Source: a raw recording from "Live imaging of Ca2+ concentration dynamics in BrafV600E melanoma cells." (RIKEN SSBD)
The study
The authors ask what triggers Ca2+ transients in mouse tumour cells, used as a proxy for prostaglandin E2 secretion, with intravital imaging, cultured-cell recordings and whole-mouse bioluminescence.

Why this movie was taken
It is one of a set of intravital recordings of tumours differing in genotype, host or age. Here parental BrafV600E mouse melanoma cells expressing GCaMP6s grow under the skin of an untreated, immunodeficient NOG mouse, imaged through a skin flap under anaesthesia by two-photon microscopy (930 nm). No stimulus or drug is recorded; tumour age is not recorded (usually 3-5 days). Green: GCaMP6s, brighter when cytosolic Ca2+ rises, though steady brightness can reflect expression or autofluorescence. Blue: second-harmonic signal, mainly collagen. Channel identities are inferred. One panel, 512 x 512 pixels, 0.828 µm per pixel; 31 frames, one every 60 s, 0 to 1803 s. Each is a maximum projection of 3 planes 5 µm apart, lightly smoothed, with fixed contrast. Events under a minute can be missed or fill one frame. There is no correction for tissue motion or focus drift. A third channel is not shown.

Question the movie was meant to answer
Do melanoma cells in an immunodeficient host show Ca2+ changes without an added stimulus, and if so, where and how often?

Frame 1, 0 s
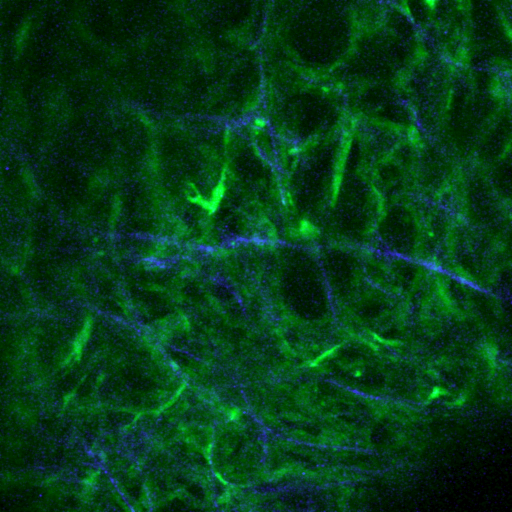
The melanoma cells are spread through subcutaneous connective tissue, most of them at a low, even GCaMP6s level that suggests resting cytosolic Ca2+. Dim, elongated cell bodies and processes run between collagen fibres marked by second harmonic. They also skirt rounded, unlabelled spaces about 40-55 µm across, probably fat cells, though vessel lumens or unlabelled cells are possible.

In cells generally, Ca2+ is pumped out or into the ER, then released through IP3 receptors or admitted through plasma-membrane channels when receptors or mechanical stress activate them. A rise can recruit cPLA2 to internal membranes, freeing arachidonic acid that COX enzymes convert towards prostaglandin E2 [PMC10945702], hence the use of Ca2+ as a proxy for secretion. NOG mice lack T, B and NK cells but keep neutrophils and macrophages [PMC7577188], so the recording asks whether tumour cells can signal without lymphocytes or an added stimulus.

A few cells already stand out: a forked shape with a long process, which could be one cell or two touching cells, several thin spindles and some compact bodies. Their brightness could mean raised Ca2+, but also high reporter expression, autofluorescent stromal or myeloid cells, or dying cells. One time point cannot separate these; a transient should rise and fall within a cell that otherwise stays in place.

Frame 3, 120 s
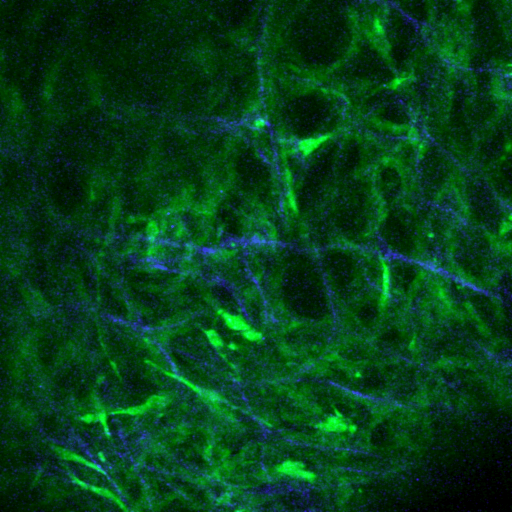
Individual melanoma cells are firing separate Ca2+ transients with no recorded stimulus. The forked cell and most of the bright spindles seen at 0 s have returned to background, while other cells have lit up. The surrounding collagen and unlabelled spaces hold their places, so focus drift or cell migration is a poor explanation, and steady expression or autofluorescence cannot account for most of these bright cells. The compact spots that persist, such as the one at a collagen junction, could still be either.

Many cells are bright in only one frame, but a long spindle along a collagen fibre stays bright at 60 and 120 s, either through one longer rise or repeated firing. By 120 s several neighbouring cells are high together, perhaps through a shared local cue such as ATP or through coupling, although one-minute sampling shows no travelling wave and chance remains possible. Release from ER stores or channel entry, followed by pump clearance, probably underlies each rise. These signals occur despite the host lacking lymphocytes.

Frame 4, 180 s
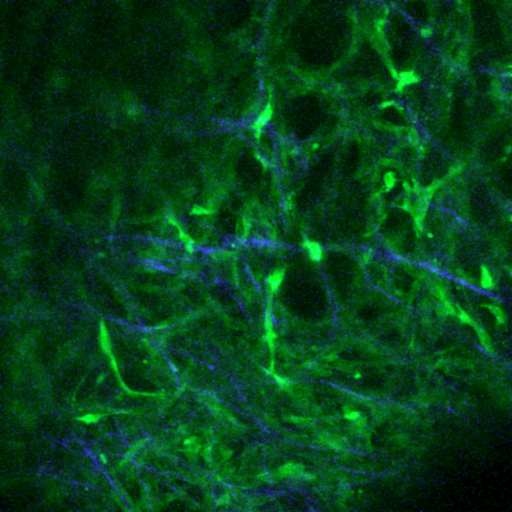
The tumour has changed almost its whole set of active cells within a minute, so Ca2+ rises are brief and mostly asynchronous. The paired compact cells, the triangular cell and the spindle that was high at 60 and 120 s have fallen to near background. A branched cell, a long cell bordering a rounded space and a compact cell on the main collagen strand have newly risen. The collagen largely holds its place, which favours release or entry followed by pump clearance over migration, although small focus shifts may contribute.

A few cells span both frames, including one in the upper right that brightens further. At the collagen junction, a bright elongated body now lies along the fibre just above the compact spot and runs onto it, probably a cell whose Ca2+ rose there beside a source that was already steady. Another bright body occupies a small, previously dark space, so that space may hold a quiet, dim reporter cell rather than fat. Several neighbours rise together at the right, but no wave is resolved; local cues or chance remain possible.

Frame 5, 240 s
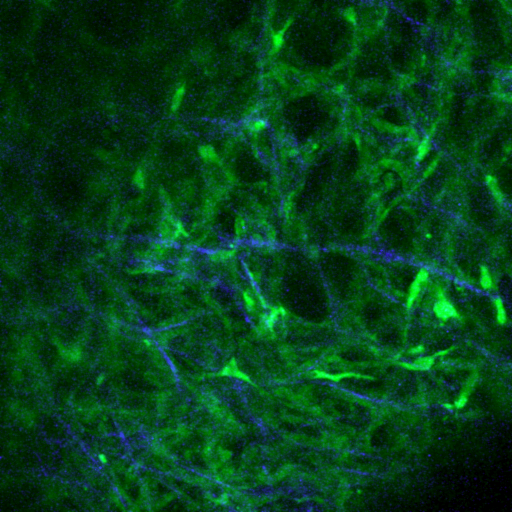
The melanoma cells have again replaced most of their active set, which supports brief, largely independent Ca2+ rises that clear within about a minute. The branched cell, the upper-right cell and the compact cell on the main collagen strand have returned close to background. Below that strand on the right, a spindle, a large rounded cell and several fibre-aligned cells are newly high. This clustering could reflect a shared diffusible or mechanical cue, but chance remains possible and no spread between cells is resolved.

The cell in the small dark space is now faint but still there, strengthening the idea that a quiet reporter cell occupies it. Along the large rounded space, the long cell has dimmed, leaving an irregular bright patch that may be its residual signal or a neighbour firing. A few cells stay high beside the right end of the strand, through either sustained or repeated rises. At the collagen junction, the elongated body has faded to a compact spot, so a steady source may lie beneath the transient.

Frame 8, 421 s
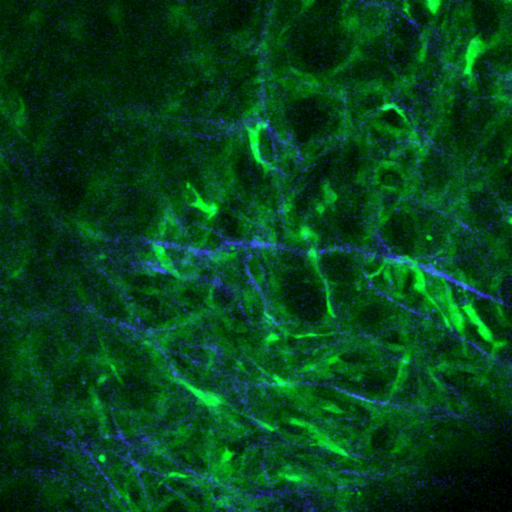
The melanoma cells keep signalling without an added stimulus, and some now fire a second time. Above the left half of the main strand, a tailed cell that was high at 0 s is high again at 300 s, and the spindle beside it, high at 60 s, is high again at 361 s: the same order, each five minutes later. The forked cell and the long fibre-aligned spindle return by 421 s, so quiet cells recover and refire, perhaps after refilling their ER stores. The forked cell now lights without the long process seen at 0 s, so that shape was two touching cells.

Activity thins around 361 s and a larger set is high by 421 s, including neighbours under the right end of the strand. With about twenty cells high at a time, such swings could arise by chance, and no spreading wave is resolved. Near that end, two compact cells only 7-8 µm apart take turns, one high until 240 s and the other at 300 and 361 s. At the collagen junction, a hooked body below the spot lights at 421 s; it lies apart from the 180 s body and is probably a different cell. Two small spots stay steady, one above the strand and one at lower left that came into view at 120 s, so they are probably autofluorescence or dying cells.

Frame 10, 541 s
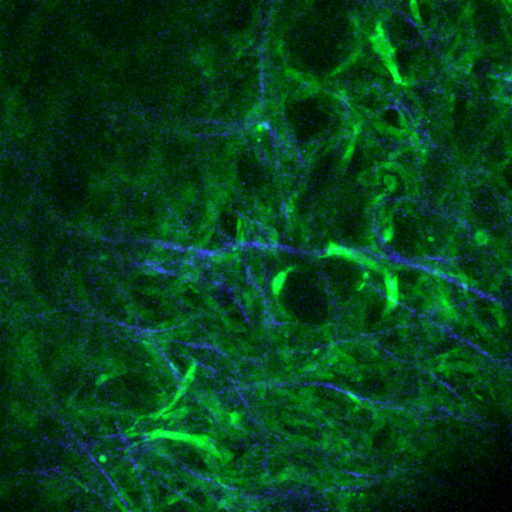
The melanoma cells have come down from the 421 s burst, and a smaller, almost entirely new set is high, so activity again swells and thins without a stimulus. Clearance varies: most of the group under the right end of the main strand falls within a minute, whereas a spindle there and a fibre-aligned cell in the deeper tissue at left decline over about two. Pump rate, continued Ca2+ entry or repeated release could explain the difference.

Around the large rounded space, the long cell on one side fades as a crescent-shaped cell rises on the opposite side. Cells sharing that border therefore fire at different times, which argues against tight coupling around it. Yet two long cells at lower left rise together, as do two adjoining bodies at the strand, possibly through a local cue, chance or, at the strand, one bent cell. The collagen junction returns to compact spots, supporting a steady source beside the transient cell.

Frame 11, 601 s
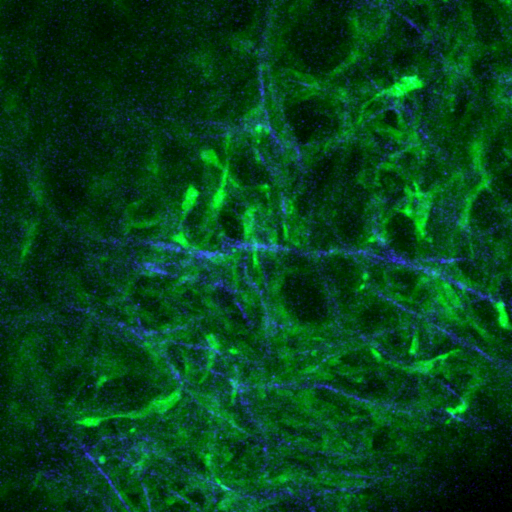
The melanoma cells are in a somewhat busier phase about three minutes after the 421 s peak, though swings of this size could be chance. Nearly all the strongly lit cells from 541 s, including the crescent cell, the pair at the main strand and the two long cells at lower left, have dropped close to background, so their Ca2+ was cleared within a minute. The rounded spaces and collagen largely hold their places.

Many of the cells now high have fired before. Just above the left half of the strand, the tailed cell is high for a third time, five minutes after 300 s as that rise followed 0 s, so it may be pacing itself. A branched cell at the right returns seven minutes after 180 s and fills through body and extensions, suggesting a cell-wide Ca2+ rise. A long cell at lower left returns eight minutes after 120 s. Other neighbours of the tailed cell are high in the same frame; ATP or strain could recruit them, but no spread is resolved and cells with their own schedules will sometimes coincide. The compact spots at the collagen junction persist, again favouring a steady source.

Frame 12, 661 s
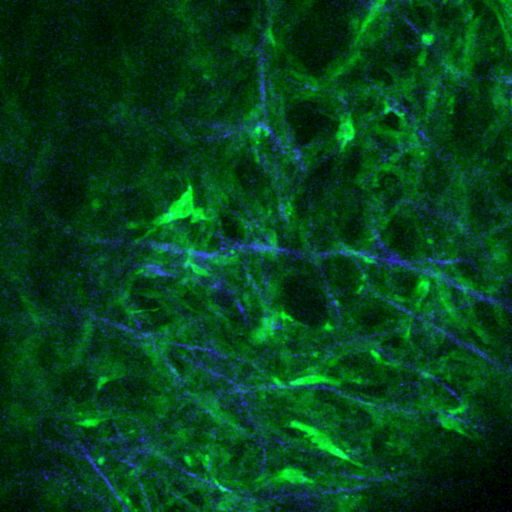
The melanoma cells have again replaced most of their active set, but the newcomers include cells seen firing earlier. Above the left half of the main strand, the tailed cell, the compact cells around it, the branched cell and the upper-right cell with its process have nearly all fallen to background, so their Ca2+ cleared within a minute. The spindle beside the tailed cell is now high, with a smaller body joining it into a triangular shape. It also fired at 60 and 361 s, each time one minute after the tailed cell, so the pair keeps a fixed order on a five-minute cycle. A signal passing between them, or a shared cue reaching them at different times, could explain this. Distant fibre-aligned spindles in the lower tissue rise in the same frame, which fits separate firing.

Two elongated bodies, one at lower left and one at lower right, have dimmed along most of their length while one end stays bright. At lower left the same happened between 120 and 180 s. Either Ca2+ stays high longer at that end, or the bright end is a second cell that follows its neighbour. The spots at the collagen junction remain, consistent with a steady source.

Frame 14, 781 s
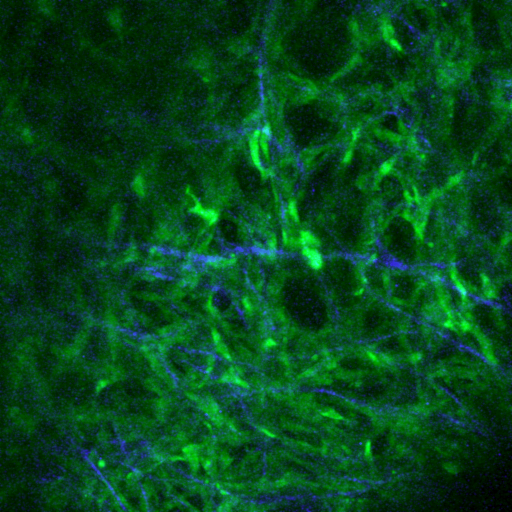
The melanoma cells keep replacing one another in the high-Ca2+ state, and the strongest signals move from the lower spindles to cells along the upright collagen fibre. The triangular pair and two large lower spindles fall within a minute, while a third near the bottom stays high at 721 s before fading, so response duration still varies. A long-tailed cell at lower left is high at 721 s through body and process, nine minutes after it fired at 180 s.

Several cells high at 781 s are repeats with their own spacing. The compact cell where the upright fibre meets the main strand fires at 180, 481 and now 781 s, five minutes apart, the forked cell for a third time after 0 and 421 s, and the branched cell at the right after 180 and 601 s. At the collagen junction, the hooked body of 421 s lights again after six minutes, with a second limb beside it that may be another cell. Repeated release or entry, with refilling in between, would give such returns. Fibre strain or a diffusible cue could link the cells down this fibre, but their spacings differ, so coincidence is likely and no order is resolved. The area under the right end of the strand is also active again.

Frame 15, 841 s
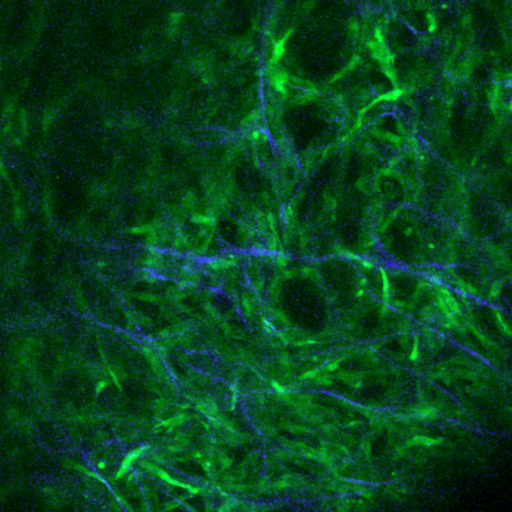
The melanoma cells again replace most of their active set within a minute, and activity along the upright collagen fibre passes from cells at and below the junction to cells above it. The two limbs at the junction fall together to compact spots near their upper ends. This fits one folded cell or two cells firing in step, and supports steady sources beside the transient signal. The large bodies at the main strand and the forked cell beside a rounded space also clear.

At upper right, a cell body and a long, tapering process are high end to end. They are probably two cells: the body lit without the process at 541 s, and the process lit without the body at 361 and 601 s. Their meeting now may be chance or a local cue. A diffusible cue or fibre strain could also have recruited the cells above the junction. However, distant spindles at lower left rise in the same interval, which fits scattered independent firing equally well, and no spread is resolved.

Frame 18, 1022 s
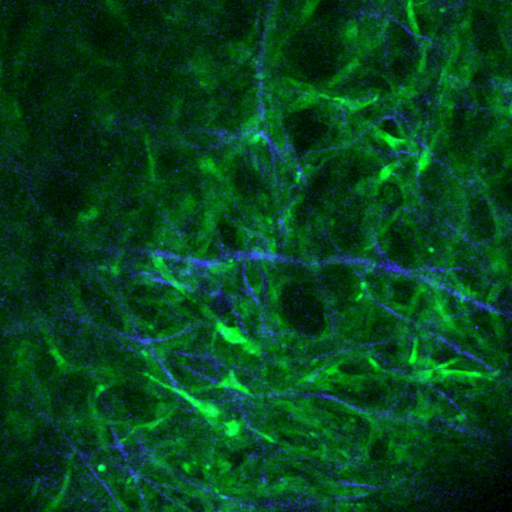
The melanoma cells pass through another quiet spell and recover without a stimulus. Most of the cells high at 841 s, including those above the collagen junction, fall by 902 s, when only scattered cells are bright. Other cells rise at 962 s, and a larger set is high by 1022 s. Neither set lasts: the pair above the left end of the main strand and the crescent cell bordering the large rounded space are high at 962 s and clear within a minute.

Much of this recovery is refiring. One of the pair is the spindle that fired at 60, 361 and 661 s, so it keeps to five minutes, although its tailed neighbour shows at most a weakly lit process at 902 s. The crescent cell returns seven minutes after 541 s. Below the strand, the large body of 120 s and the triangular cell are high again, and the long fibre-aligned cell of 60 and 421 s is lit through body and process, which fits a cell-wide Ca2+ rise. ATP or strain might recruit such neighbours, but their earlier rises did not coincide and another cluster rises at upper right in the same minute, so chance remains likely.

A club-shaped cell at lower right, high at 841 s and dim between, is bright again, probably having refilled its stores and refired. The unchanging spots remain, again suggesting steady sources.

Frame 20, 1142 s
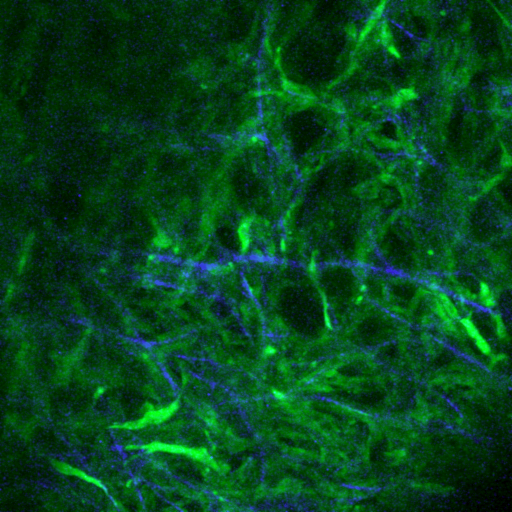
The melanoma cells again clear one active group and recruit another, with no recorded stimulus. Below the main strand, the large body and triangular cell fall by 1082 s, while the long-process cell and its compact neighbour keep a weak signal before reaching background, so clearance is slower in some cells. At 1082 s a branched cell at lower right is high. By 1142 s it has faded, and three large spindles at lower left are high together. Two of them have fired before, one at 541 s and one at 120 and 601 s, so they do not always rise together, and chance could explain this meeting.

At the collagen junction, the hooked body lights at 1082 s, five minutes after 781 s and eleven after 421 s, so it repeats loosely, perhaps paced by store refilling. Beside the large rounded space, the compact body on the strand is high first, then the process below it. At 421 and 481 s the order was reversed, and the body fired without the process at 180 and 781 s, so these are probably two cells rather than Ca2+ moving along one.

The round spot at lower left, steady since 120 s, fades at 1082 s and is gone by 1142 s. It probably left the imaged depth as the tissue slowly shifted, although a dying cell could also have been lost.

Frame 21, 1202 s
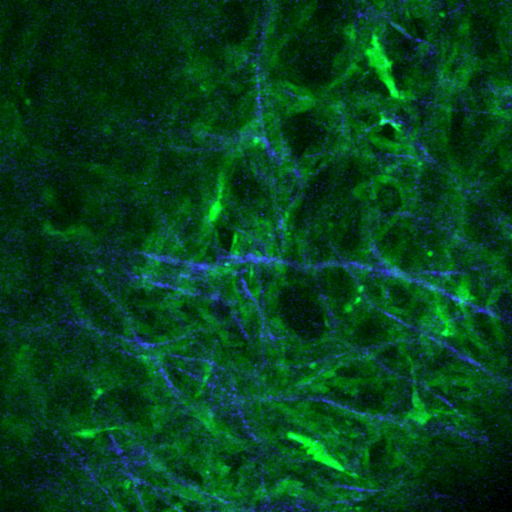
The melanoma cells enter another sparser phase, with high Ca2+ confined mainly to a few well-separated cells. The three large spindles at lower left have all dropped to background, so each cleared within a minute. A small cell end to the left of the uppermost one is now high, as it was at 180 and 661 s, each time a minute after that spindle had been high. It stayed dim at 1142 s while the spindle was bright, so the two are probably separate cells or compartments, with one following the other. The long process beside the large rounded space also falls to a trace.

The newly high cells are far apart and have fired before: a large spindle in the lower tissue, last high at 661 s, a branched cell at lower right, last high at 300 s, and the tailed cell above the main strand, high at 0, 300 and 601 s. The tailed cell's ten-minute gap is twice its usual one, so it may have skipped a cycle or fired unseen between samples. This dispersal fits cells keeping their own schedules better than local spread. The large spindle shows the same jagged outline as at 661 s, so its ragged edge is probably its real shape. At upper right, a long cell dims as a large body beside it becomes high, through local recruitment or chance.

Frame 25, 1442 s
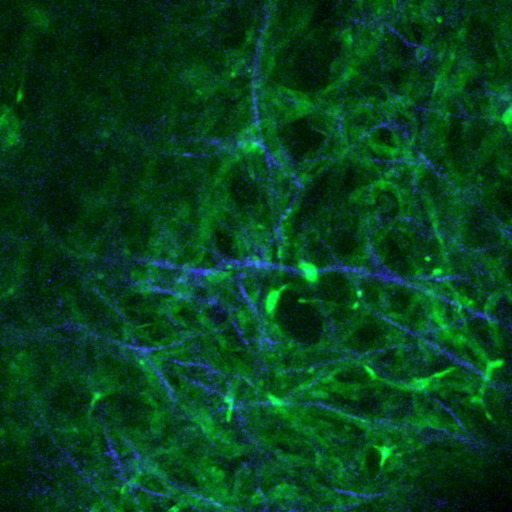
The melanoma cells keep signalling without a stimulus, passing through a sparse phase at 1382 s before a modest new set rises at 1442 s. The branched cell at lower right builds from 1202 to 1262 s, filling its body and long process, then clears by 1322 s. Its rise therefore spans more than one sample, although repeated firing is possible. Above the left half of the main strand, the spindle is high at 1262 s, again a minute after its tailed neighbour, and the forked cell beside it fires for a fourth time.

At the collagen junction, the hooked body lights at 1382 s and falls again. Its gaps since 421 s are six, five and five minutes, which strengthens the case for loosely paced refiring, perhaps set by store refilling.

In the lower-right tissue, a short segment stays high from 1322 s, and by 1442 s a process and body beyond it are also high. The segment was lit alone at 661 and 721 s, so it is probably a separate cell rather than the start of a rise through one cell. Around the large rounded space, the crescent cell and the compact body on the strand are high together, but their gaps differ, seven and eight minutes against five to six, so this looks like coincidence.

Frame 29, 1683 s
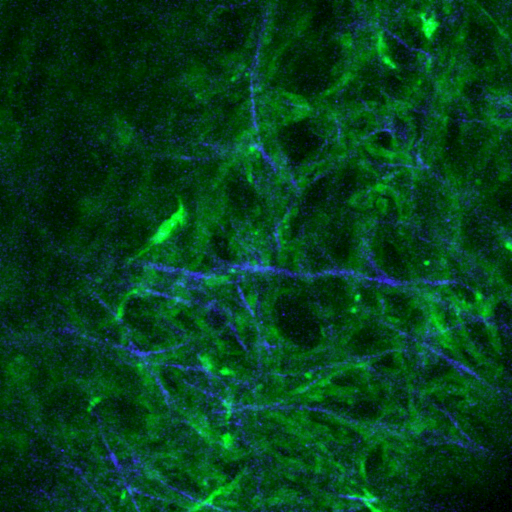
The melanoma cells keep exchanging one high-Ca2+ set for another, but fewer take part: about 12 are high at a time, against about 20 during the first twenty minutes. The resting signal is nearly unchanged, so less frequent firing is more likely than bleaching, although slow depth shift, anaesthesia or the imaging itself could contribute. The crescent cell and the body on the main strand both clear by 1502 s. A large spindle in the lower tissue, high at 661 and 1202 s, and a cell under the strand's right end are strongly lit at 1563 s.

Above the left end of the strand, the tailed cell and a compact cell are high at 1623 s, then fall as the spindle between them rises by 1683 s. All five rises of the tailed cell have been followed a minute later by this spindle. The latest gap is seven minutes in both rather than five, so they lengthen together, which favours a link or a shared pacemaker over chance. ATP, strain or coupling could carry it, but none is measured.

In the lower-right tissue, the body of the long cell fades at 1502 s while its far process and the short segment stay lit, which fits a separate segment beside a process that clears more slowly. The paired compact spots below the strand, visible since 481 s, persist, again suggesting steady sources.

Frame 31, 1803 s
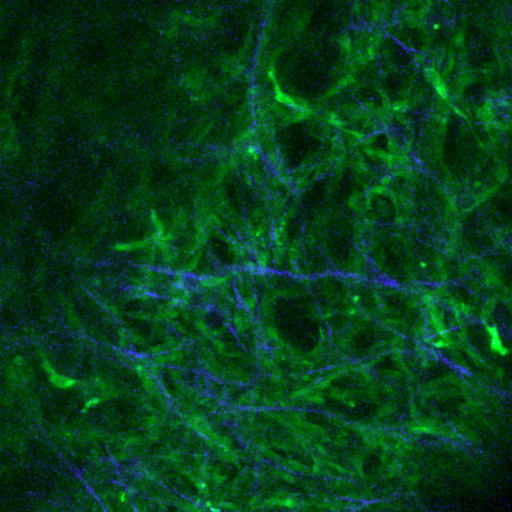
The melanoma cells clear almost the whole 1683 s set by 1743 s, reach the quietest minute of the recording, then recruit a different set, so unprompted Ca2+ activity continues to the end of the half-hour but at under half its earlier level. One compact cell in the lower tissue stays high through 1743 s before falling, probably by longer entry or repeated release.

Above the left end of the main strand, the large spindle goes quiet and a branched cell appears beside its site two minutes later. That gap makes direct relay from the spindle less likely, though the site recurs. Other cells rise far apart by 1803 s: a bent cell above the collagen junction, a body and tapering process at upper right, a bright cell at the right edge and a tailed cell at lower left. This scatter favours independent firing in a host without lymphocytes. Whether each rise releases prostaglandin E2 is not shown; in cultured MDCK cells only about a tenth of Ca2+ transients did so detectably [PMC10945702].

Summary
Melanoma cells lie among collagen fibres and around unlabelled rounded spaces. They mostly rest at low GCaMP6s brightness and switch transiently into a high-Ca2+ state. Release from ER stores or channel entry, followed by pump clearance, probably produces each rise, although no pathway was tested.

The active set was replaced almost every minute: only about 6% of events were still high in the next frame, although some cells stayed high for two samples. Yet the same cells came back. About two-thirds of the bright outlines reappeared at the same place three or more minutes later, against 2% expected by chance, with a median gap of about seven minutes. Activity fluctuated around roughly 20 high cells per frame for twenty minutes, then fell to about 11, with the lowest point at 1743 s and some recovery at 1803 s. Sites shifted between the main strand, the collagen junction, the lower spindles and the upper right, and no spreading wave was resolved. Over the half-hour the tissue moved steadily by about 25 µm and the imaged depth changed slowly, so focus change may explain some appearances and losses.

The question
Yes for whether and where; only roughly for how often. Cells in this lymphocyte-deficient host show repeated Ca2+ rises without an added stimulus, across most of the tissue, in spindle, branched and compact cells. Individual cells fired two to six times in half an hour, typically five to ten minutes apart: the compact cell on the main strand at 180, 481, 781, 1082 and 1442 s, the crescent cell at 541, 962 and 1442 s, and the hooked body at the collagen junction at 421, 781, 1082 and 1382 s. Rises shorter than a minute can fall between samples, so true rates may be higher. The other NOG recording also shows refiring at fixed sites and a late fall, but with fewer active cells. Flap surgery or anaesthesia could itself provoke signals. Without an immunocompetent comparison, the movie cannot show how lymphocytes affect activity, and PGE2 is not measured; in MDCK cells only about a tenth of Ca2+ transients triggered detectable PGE2 signalling [PMC10945702].

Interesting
1. Many cells seem to refire on their own slow schedule. A spindle above the left half of the strand fired at 60, 361, 661, 962, 1262 and 1683 s. This could reflect store refilling or recurrent local ligand. Recurrence is well supported; the exact timing is limited by minute sampling. Image every second with motion correction, then block SERCA or IP3 receptors.

2. A few neighbours may be linked. A tailed cell fired at 0, 300, 601, 1202 and 1623 s, and the spindle beside it followed one minute later every time. At lower left, a cell end was high a minute after each of three rises of its neighbour. Across the whole field, however, cells within 50 µm were high together no more often than chance. Confidence in the pairs is moderate because they were picked out afterwards. Faster imaging, an ATP sensor, and P2 and gap-junction blockers would test the link.

3. Activity nearly halves in the last ten minutes while resting brightness barely changes. Waning after surgery, anaesthesia, imaging load or depth shift could each cause this. The fall is clear; its cause is not. Longer recordings with focus correction and intermittent illumination would separate these.

